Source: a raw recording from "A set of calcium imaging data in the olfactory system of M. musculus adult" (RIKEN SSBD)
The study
The authors use in vivo two-photon GCaMP imaging in adult mice to record sensory neuron cell bodies, their axon terminals in olfactory bulb glomeruli, and mitral/tufted cells, comparing activity during different nasal airflows and during odors at several dilutions.

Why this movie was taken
It is one recording of many, and was not selected for what it shows. It films mitral/tufted cells (dendrites in glomeruli, inferred). Odor: octylamine 1:100; airflow: periodic, one artificial sniff per 0.6 s (both inferred from labels; a companion recording uses continuous flow). Stimulus times are not recorded; odor onset at about 54 s is inferred; its end is unknown. GCaMP brightens when calcium rises; variant not recorded. Both panels show the same 509 x 24 µm strip, 0.66 µm per displayed pixel. Top: fluorescence (gray). Bottom: dF/F against the 47-52 s mean: black no change, red +30%, yellow +80%, white +150% or more, blue -25%, cyan -50%. 207 frames, 0.106 s apart, each the mean of 3 scans, cover 47.0-68.8 s of a 76 s recording. Spatially smoothed; no motion or bleaching correction.

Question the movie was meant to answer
Does fluorescence change along the strip around the odor period under periodic airflow, and if so where, when and in which direction?

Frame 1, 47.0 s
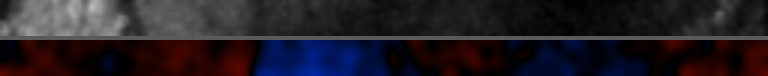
The strip crosses the glomerular layer of the olfactory bulb, where mitral and tufted cells send their apical dendritic tufts into glomeruli. Each glomerulus normally collects axons from sensory neurons expressing one receptor type. Those axons release glutamate onto the tufts, while periglomerular and short-axon cells inhibit both sides, so a glomerulus can be excited or suppressed by an odor. Sensory neurons can also respond to the mechanical push of air, so the artificial sniffs every 0.6 s may pace the network before octylamine arrives.

At 47 s, before the inferred onset, the tufts are already active, and not in unison. A brightly labelled patch at one end and its dimmer neighbour, split by a dark gap and probably separate glomeruli, sit slightly above their own baseline mean. The next segment, roughly 85 µm wide and so about glomerulus-sized, lies clearly below its mean, with a sharp border against the neighbour. That abrupt edge suggests calcium fluctuates by glomerulus, perhaps with sniff phase or spontaneous bursting; a single frame cannot say which. Resting brightness mixes indicator level, dendrite density and focus, so it does not rank activity, and small deviations in the dimmest stretches could be noise.

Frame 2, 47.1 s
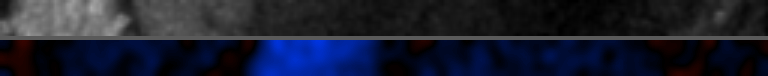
Calcium is falling along most of the strip at once, so this 0.1 s step looks like a shared decline between artificial sniffs. The glomerulus-sized segment that was already low sinks a little further, to about 17% below its own baseline mean. Its signal drops fairly evenly across its width and ends abruptly on both sides, which strengthens the idea that the dendritic tufts of one glomerulus rise and fall together through shared sensory input and their coupling. Because the baseline spans 47-52 s, this segment must be brighter at other times in that window, so the low may be a trough between bursts, with calcium being cleared after earlier firing, rather than active inhibition.

The two brighter neighbours slip from slightly above to slightly below their means, and the nearer one falls as far in this step, about 8%, as the low segment does. A shared fall is expected if one sniff drives them all, but small tissue movement or detector fluctuation could also do it. A sniff lasts about six frames, so one step cannot establish the rhythm.

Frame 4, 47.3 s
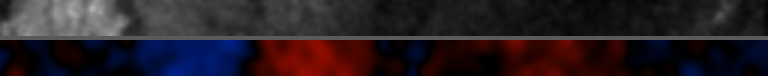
The glomerulus that was in a trough has swung to an upstroke: within about 0.2 s its tufts go from about 17% below their baseline mean to roughly 15% above it. They are still slightly low halfway through, then rise across the full width up to the same sharp borders. This supports the earlier reading of a trough between bursts rather than lasting suppression. Glutamate from sensory axons probably depolarizes the tufts, with external tufted cells and dendritic coupling synchronizing them and calcium entering as they fire.

The dimmer neighbour moves the other way, to about 10% below its mean, while the brightest glomerulus barely changes. Opposite signs across one border argue against a shared illumination change or a simple shift. The neighbours may follow different sniff phases, or local interneurons may inhibit one as the other fires. A dimmer stretch farther along rises too, by about 10% across some 60 µm, coherently enough that it is probably sniff-driven dendrite rather than noise. The rise fits within one sniff cycle, though it must recur to show pacing by airflow.

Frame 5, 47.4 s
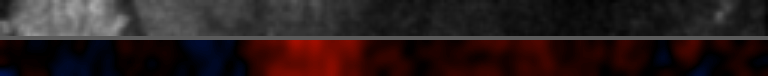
The dimmer neighbour is now catching up: in about 0.1 s its tufts climb from roughly 10% below their baseline mean to close to it, while the active glomerulus holds at its peak, about 15% above its mean. One is rising as the other levels off, so the opposite signs of the previous frame look more like a lag of one or two frames than one glomerulus steadily suppressing the other. Sensory axons carrying different receptors could reach threshold at different points in the same sniff; a brief pulse of interneuron inhibition that has just ended would look similar. Mitral/tufted populations are known to differ in latency after one inhalation, more than their sensory input does [PMC6597857].

The recovery is uneven: the neighbour's side away from the active glomerulus is at or just above its mean, while the nearer side stays a few percent low, a difference small enough to be noise. The dim stretch farther along is now weakly raised across more of its length, and the brightest glomerulus stays near its mean. The lag needs to recur on later sniffs to count as phase.

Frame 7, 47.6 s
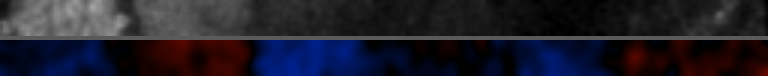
The active glomerulus has finished its burst and its tufts are clearing calcium: in about 0.2 s they drop from about 15% above their baseline mean, through roughly zero, to about 11% below it. From the low near 47.1 s through the peak to this still-falling phase takes about 0.5 s, close to one 0.6 s artificial sniff. That fits pacing by airflow, but it is still only one cycle.

The dimmer neighbour crosses above its mean just as this glomerulus falls, peaks near +10% and is still about 6% up, on both its near and far sides. This strengthens the lag reading: its tufts probably fire later in the same sniff, through slower sensory drive or release from interneuron inhibition. The brightest glomerulus slips about 5% below its mean, and a dim stretch farther along falls too.

The fall is fast for GCaMP, so breathing-linked movement in depth could contribute, although the glomerular borders stay in place.

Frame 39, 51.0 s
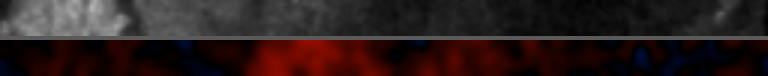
The glomeruli keep cycling before the inferred odor onset, with no sign of a new sustained state. The active glomerulus repeats its earlier sequence: its tufts fall from about 15% above their baseline mean to about 17% below in roughly 0.3 s, then climb back to 15% above and hold there at 51.0 s. Its bursts recur every 0.6 s, one per artificial sniff, and companion recordings of the same tissue under continuous airflow lack this rhythm. The airflow pulses therefore pace it, probably through mechanically driven sensory input; other work finds airflow responses in about half of glomeruli, differing by receptor [PMC13116878].

The dimmer neighbour again peaks about 0.15-0.2 s later, at about +10-20%, then dips as the active glomerulus recovers, so the lag is a repeatable phase difference. The brightest glomerulus drifts by up to about 10%, only partly in step with the sniff; fluctuations almost as large occur without airflow pulses, so its pacing is uncertain.

Different receptor inputs or interneuron timing could set these phases. Movement locked to the airflow pulses remains possible, though it would have to shift neighbouring glomeruli in different phases. This ongoing oscillation is the background for judging any octylamine response.

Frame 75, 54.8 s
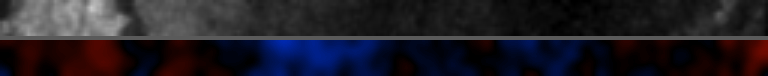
About 0.8 s after the inferred odor onset, the glomeruli are still cycling with the artificial sniffs, and no tuft population has moved to a sustained high or low. The active glomerulus goes from about 15% below its baseline mean at 54.3 s to 16% above by 54.5 s, holds briefly, then falls to about 10% below at 54.8 s, the same size and pace as before. Its present low is therefore a trough, not odor suppression.

The brightest glomerulus follows about 0.1 s later, peaking near +10%, and the dimmer neighbour rises last. The neighbour's tufts reached about 16% at 54.1-54.2 s but only about 6% on the next cycle; alternation of this kind also occurred earlier, so it is probably cycle-to-cycle variation, although a brief odor effect is possible. The far end also brightens after 54.6 s, by about 13%, but it is dim and at the field edge.

Octylamine may not have reached the epithelium yet, or these receptors may respond weakly to it.

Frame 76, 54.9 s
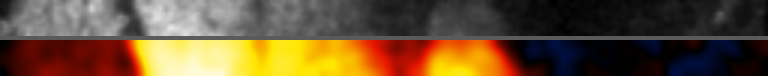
Octylamine has probably now reached the sensory epithelium: within one 0.1 s step the tufts of several glomeruli fill with calcium, far beyond the sniff cycle. The dimmer neighbour leaps from near its baseline mean to about +120%, and the active glomerulus goes from its trough at about -10% to roughly +75%. Farther along, a segment about 50 µm wide, barely distinguishable before, rises to about +65% and gains a clear outline, so it is probably another glomerulus whose receptors the odor activates.

The rise starts about 0.4 s after the previous upstroke, somewhat earlier than the 0.6 s rhythm predicts, so odor drive may have brought the tufts to threshold early in this sniff, or the switch of flow may have advanced the pulse. Strong glutamate release from sensory axons probably recruits external tufted cells and mitral/tufted dendrites together, overriding the neighbour's usual lag.

The brightest glomerulus is only about 13% up, so it is either not responding or lagging, and the far stretch remains near baseline. Such unequal changes argue against tissue movement. The weak-response idea does not hold for the three strong responders, and the far-end brightening has not lasted.

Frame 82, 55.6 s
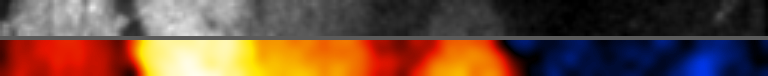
Octylamine now drives large calcium bursts locked to the sniff, and each glomerulus clears them at its own pace. The brightest glomerulus joins about 0.1 s late, going from about +13% to +75% and then to about +110% before falling to roughly +25%. It was lagging, as it did on the last sniff before the response.

The active glomerulus peaks near +90% and drops almost to baseline by 55.5 s, then jumps to about +60% in 0.1 s. The odor-activated segment farther along peaks near +130%, decays to about +27% and also turns up. These second upstrokes come about one sniff after the first, so fresh odor input probably re-excites the tufts each cycle.

The dimmer neighbour reaches +150%, the top of the measured range, and never falls below about +105%, so its calcium carries over between sniffs, probably through prolonged sensory input or dendritic depolarization. The dim far stretch sinks about 5-7%, and one patch within it about 16%. Companion recordings of the same tissue show the same fall at each odor onset, with pulsed or continuous airflow, so it is reproducible rather than noise; lateral inhibition and reduced receptor drive are both possible.

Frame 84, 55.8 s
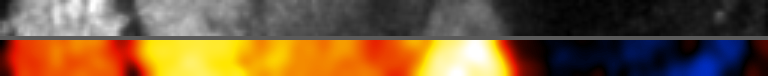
The second odor-driven burst spreads through the glomeruli in sequence, and each population handles it differently. The odor-activated segment jumps from about +55% to around +140% in 0.1 s and holds near there, slightly exceeding its first burst. Octylamine may still be building up at the epithelium, or new calcium may be adding to what the tufts had not yet cleared. The active glomerulus peaks at only about +90%, much as before, and is already back near +60%.

The dimmer neighbour is past its peak, easing from about +125% to +88%, while the brightest glomerulus is still climbing, from about +26% to +45%. The brightest thus keeps its lag, but the neighbour now peaks together with the active glomerulus instead of 0.15 s after it; strong receptor drive probably brings its tufts to threshold sooner.

The stretch between the active glomerulus and the segment doubles to about +48%, from its own dendrites or light scattered from both sides. The far patch stays about 12-16% down throughout, with no burst of its own as its neighbours fire, which favours suppression over noise.

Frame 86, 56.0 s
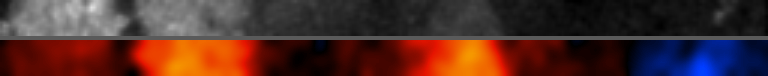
The odor-driven tufts are in the falling phase of the second sniff, and all the responding glomeruli clear calcium together over about 0.2 s. The active glomerulus drops from about +60% nearly to its baseline mean, and the odor-activated segment from about +130% to +50%. The dimmer neighbour retains about as much, near +46%, but that is well under its earlier floor near +105%, so its carry-over between sniffs is shrinking.

The brightest glomerulus was barely still climbing: it turns over near +45% and falls to about +14%, less than half its first burst. Sensory adaptation or inhibition recruited by the first burst could blunt it, while the segment's second burst was no smaller than its first, so the change is glomerulus-specific.

The far suppression sharpens: the stretch nearer the segment rises to slightly above baseline, while the far patch deepens from about -12% to -17%. That favours local inhibition or lost receptor drive, though shared movement in depth could exaggerate such a fast, simultaneous change.

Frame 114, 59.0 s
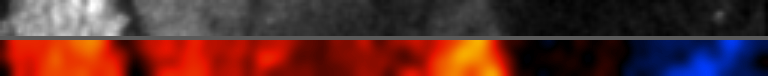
Five sniffs on, octylamine still drives a burst of calcium on every sniff, so the response is sustained rather than an onset transient. On the latest sniff the active glomerulus leads, its tufts rising to about +20% while the dimmer neighbour is still at baseline; both reach about +100% or more 0.1-0.2 s later. The active glomerulus has not adapted: its bursts have grown from about +90% to about +115%. The brightest glomerulus and odor-activated segment peak later, near +60% and +105%. The segment's peaks have shrunk steadily from about +140%, so its sensory neurons or tufts probably are adapting.

The neighbour has changed most: within about three sniffs its tufts came to clear to about baseline between bursts, where they once held +105%. Its sensory input or dendritic depolarization has probably become briefer, perhaps curtailed by periglomerular inhibition. The brightest glomerulus exceeds its weak second burst, so adaptation there was not progressive.

The far patch deepens slowly to about 17-21% down and varies by only 2-3% within each sniff. That argues against sniff-locked movement and supports tonic inhibition or steadily reduced drive, but slow drift in depth or bleaching could also contribute in such dim tissue.

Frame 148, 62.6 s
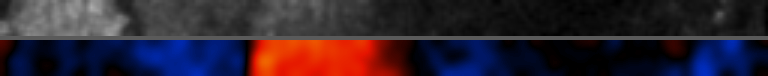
The odor response stops together in all four glomeruli, and then one of them restarts. Bursts continue on every sniff to about 60.5 s; the next, due near 61.1 s, is missing everywhere, even in the weakly cycling dim stretch. By 61.5 s the active glomerulus and its neighbour are about 25-28% below baseline and the brightest about 16%; the odor-activated segment slips only to about -5%. The odor has probably just ended. Recordings elsewhere describe post-odor activity that inverts the odor response [PMC13066794], and intrinsic after-effects, interneuron inhibition or lost sensory drive could produce it. A skipped airflow pulse at the switch could also explain the silent cycle.

At 61.7 s the active glomerulus resumes the sniff rhythm, reaching about +60% and then +100%, six times its pre-odor peaks. The neighbour stays silent longer, reaching about -31% near 62.2 s, then rises only to about -4%, roughly 0.1 s after the active glomerulus, so its lag is back. Companion recordings under continuous airflow show similar post-odor lows but no restart of bursts, so these bursts need the airflow pulses; residual odor could still sensitize the response.

The brightest climbs back to baseline by 62.6 s, the segment is about 8% low, and the far patch eases from about -23% to -12%. The patch's recovery argues against bleaching; depth drift remains possible.

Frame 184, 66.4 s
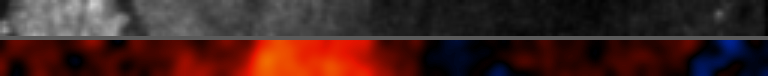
The dimmer neighbour recovers from its suppression and again fires on the sniff, so its loss of bursts was temporary. Its peaks build over four sniffs, from about +40% near 63.1 s through +60% to +70% by 64.3 s, then hold at +62-70% to 66.1 s, well above the pre-odor +10-20%. It is back near +13% at the next trough. The active glomerulus still leads by 0.1-0.2 s, but its peaks shrink gradually, from about +100% at 63 s to +75% by 66 s.

Residual octylamine fading uniformly would not explain one response growing while the other shrinks. More likely the neighbour's sensory neurons are recovering from adaptation, or interneuron inhibition is lifting, while the airflow pulses drive both. In companion recordings with continuous airflow the neighbour also rebounds at this time, by about 15-20%, but without clear sniff bursts, so the rebound and the airflow rhythm probably add.

The odor-activated segment climbs slowly from about -12% to baseline without large bursts, and the brightest glomerulus moves only between about -8% and +7%. The far patch rises steadily from about -14% to within 5% of baseline. These recoveries argue against bleaching, though reversible movement in depth remains possible.

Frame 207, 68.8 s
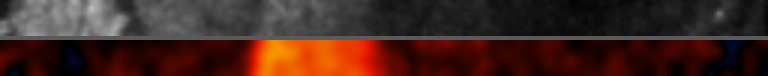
The active glomerulus's enlarged sniff rhythm is winding down, though it has not returned to its pre-odor size. Its tufts peak near +73%, +69%, +62% and +58% on successive sniffs, clear to about baseline at 68.6-68.7 s, then refill to about +47% in a single 0.1 s step as the next burst begins. A gradual decline fits a fading after-effect of the odor: sensory neurons or the axon-to-tuft synapse still over-respond to airflow, or trace octylamine lingers and washes out.

The dimmer neighbour peaks 0.1-0.2 s later, as before the odor, and also shrinks steadily, from about +57% to +38%. The two now decline together, so a shared fading cause is easier to accept here than while the neighbour was still recovering.

The odor-activated segment rises weakly to about +13-17% near the neighbour's peak, while the brightest glomerulus stays within about 8% of its mean, so their strong odor bursts have not returned. The far patch is past baseline, at about +5-10%, which companion recordings also show late; its suppression was reversible and may end in a small rebound.

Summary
Sensory axons carrying one receptor type release glutamate onto mitral/tufted dendrites in each glomerulus, while local interneurons shape timing and sign. Before odor (47-54.8 s), the active glomerulus cycled by about ±15% every 0.6 s, one cycle per artificial sniff, and its dimmer neighbour peaked about 0.16 s later. Companion recordings with continuous airflow lack this rhythm, so the airflow pulses pace it.

At 54.9 s octylamine probably reached the epithelium. The neighbour, the active glomerulus and an odor-activated segment rose within about 0.1 s, and the brightest glomerulus followed. Bursts then came on every sniff until about 60.5 s: the active glomerulus grew from +90% to about +115%, the segment shrank from +140% to about +95%, and the neighbour, which at first held above +105% between sniffs, cleared to baseline by about 57.3 s. Meanwhile a far patch sank to about -20%, deepest at 60-61 s, and returned to baseline by about 67 s.

Around 61 s the bursts stopped together; by 61.5-62.2 s the active glomerulus had fallen to about -25% and the neighbour to about -30%. The active glomerulus restarted at 61.7 s with bursts near +100%, and the neighbour from about 63 s, reaching +70%. Both were declining at the end, to about +58% and +38%.

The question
Yes. The movie clearly shows where, when and in which direction fluorescence changes, but only partly shows why. Four glomerulus-sized regions rise, three at 54.9 s and the brightest just after, and burst with the sniffs to 60.5 s. The far patch falls throughout that period. After it, all four lose their bursts and dip below baseline, the segment only slightly; two resume enlarged sniff rhythms, which fade by 68.8 s. A second periodic recording repeats this sequence. Two continuous-airflow recordings repeat the odor bursts, the dips and the far-patch loss, but have neither the pre-odor rhythm nor the enlarged bursts afterward. Odor onset is inferred and its end is not recorded, although the common stop near 61 s suggests it. Sideways movement stays under about 1 µm and does not follow the changes; depth movement cannot be excluded. The largest neighbour and segment bursts reach the top of the measured range, and the percentages are probably underestimates because detector offset remains.

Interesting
1. After the odor, the active glomerulus answers airflow with bursts about six times its pre-odor peak, fading over 7 s, and the neighbour does so after a delay. The bursts need airflow pulses, since continuous flow shows none. Airflow sensitivity raised by the odor, or trace odor delivered by each pulse, could explain this. Sure of the effect, unsure of the cause. Test: measure odor at the nose, stop the airflow pulses after odor, and record sensory axons.

2. All sniff-locked activity misses one cycle near 61 s, then glomeruli recover at different times. This could be a post-odor inversion, as described in mouse glomeruli [PMC13066794], or a pulse lost when the odor was switched off. Fairly sure of the gap; unsure of the cause. Test: record nasal pressure.

3. The far patch is suppressed for many sniffs, with little sniff modulation, and recovers fully in every trial examined, which argues against bleaching and random drift. It could be lateral inhibition or reduced receptor drive. Moderately sure it is neural. Test: a calcium-independent reference fluorophore, axon-terminal imaging, and GABA receptor block.

4. The neighbour lags the active glomerulus by 0.16 s before odor, by about 0.03 s during it and by 0.14 s afterward, so sniff phase may depend on drive strength. Fairly sure of the order, though 0.1 s frames limit precision. Test: faster scans across dilutions and sniff rates.

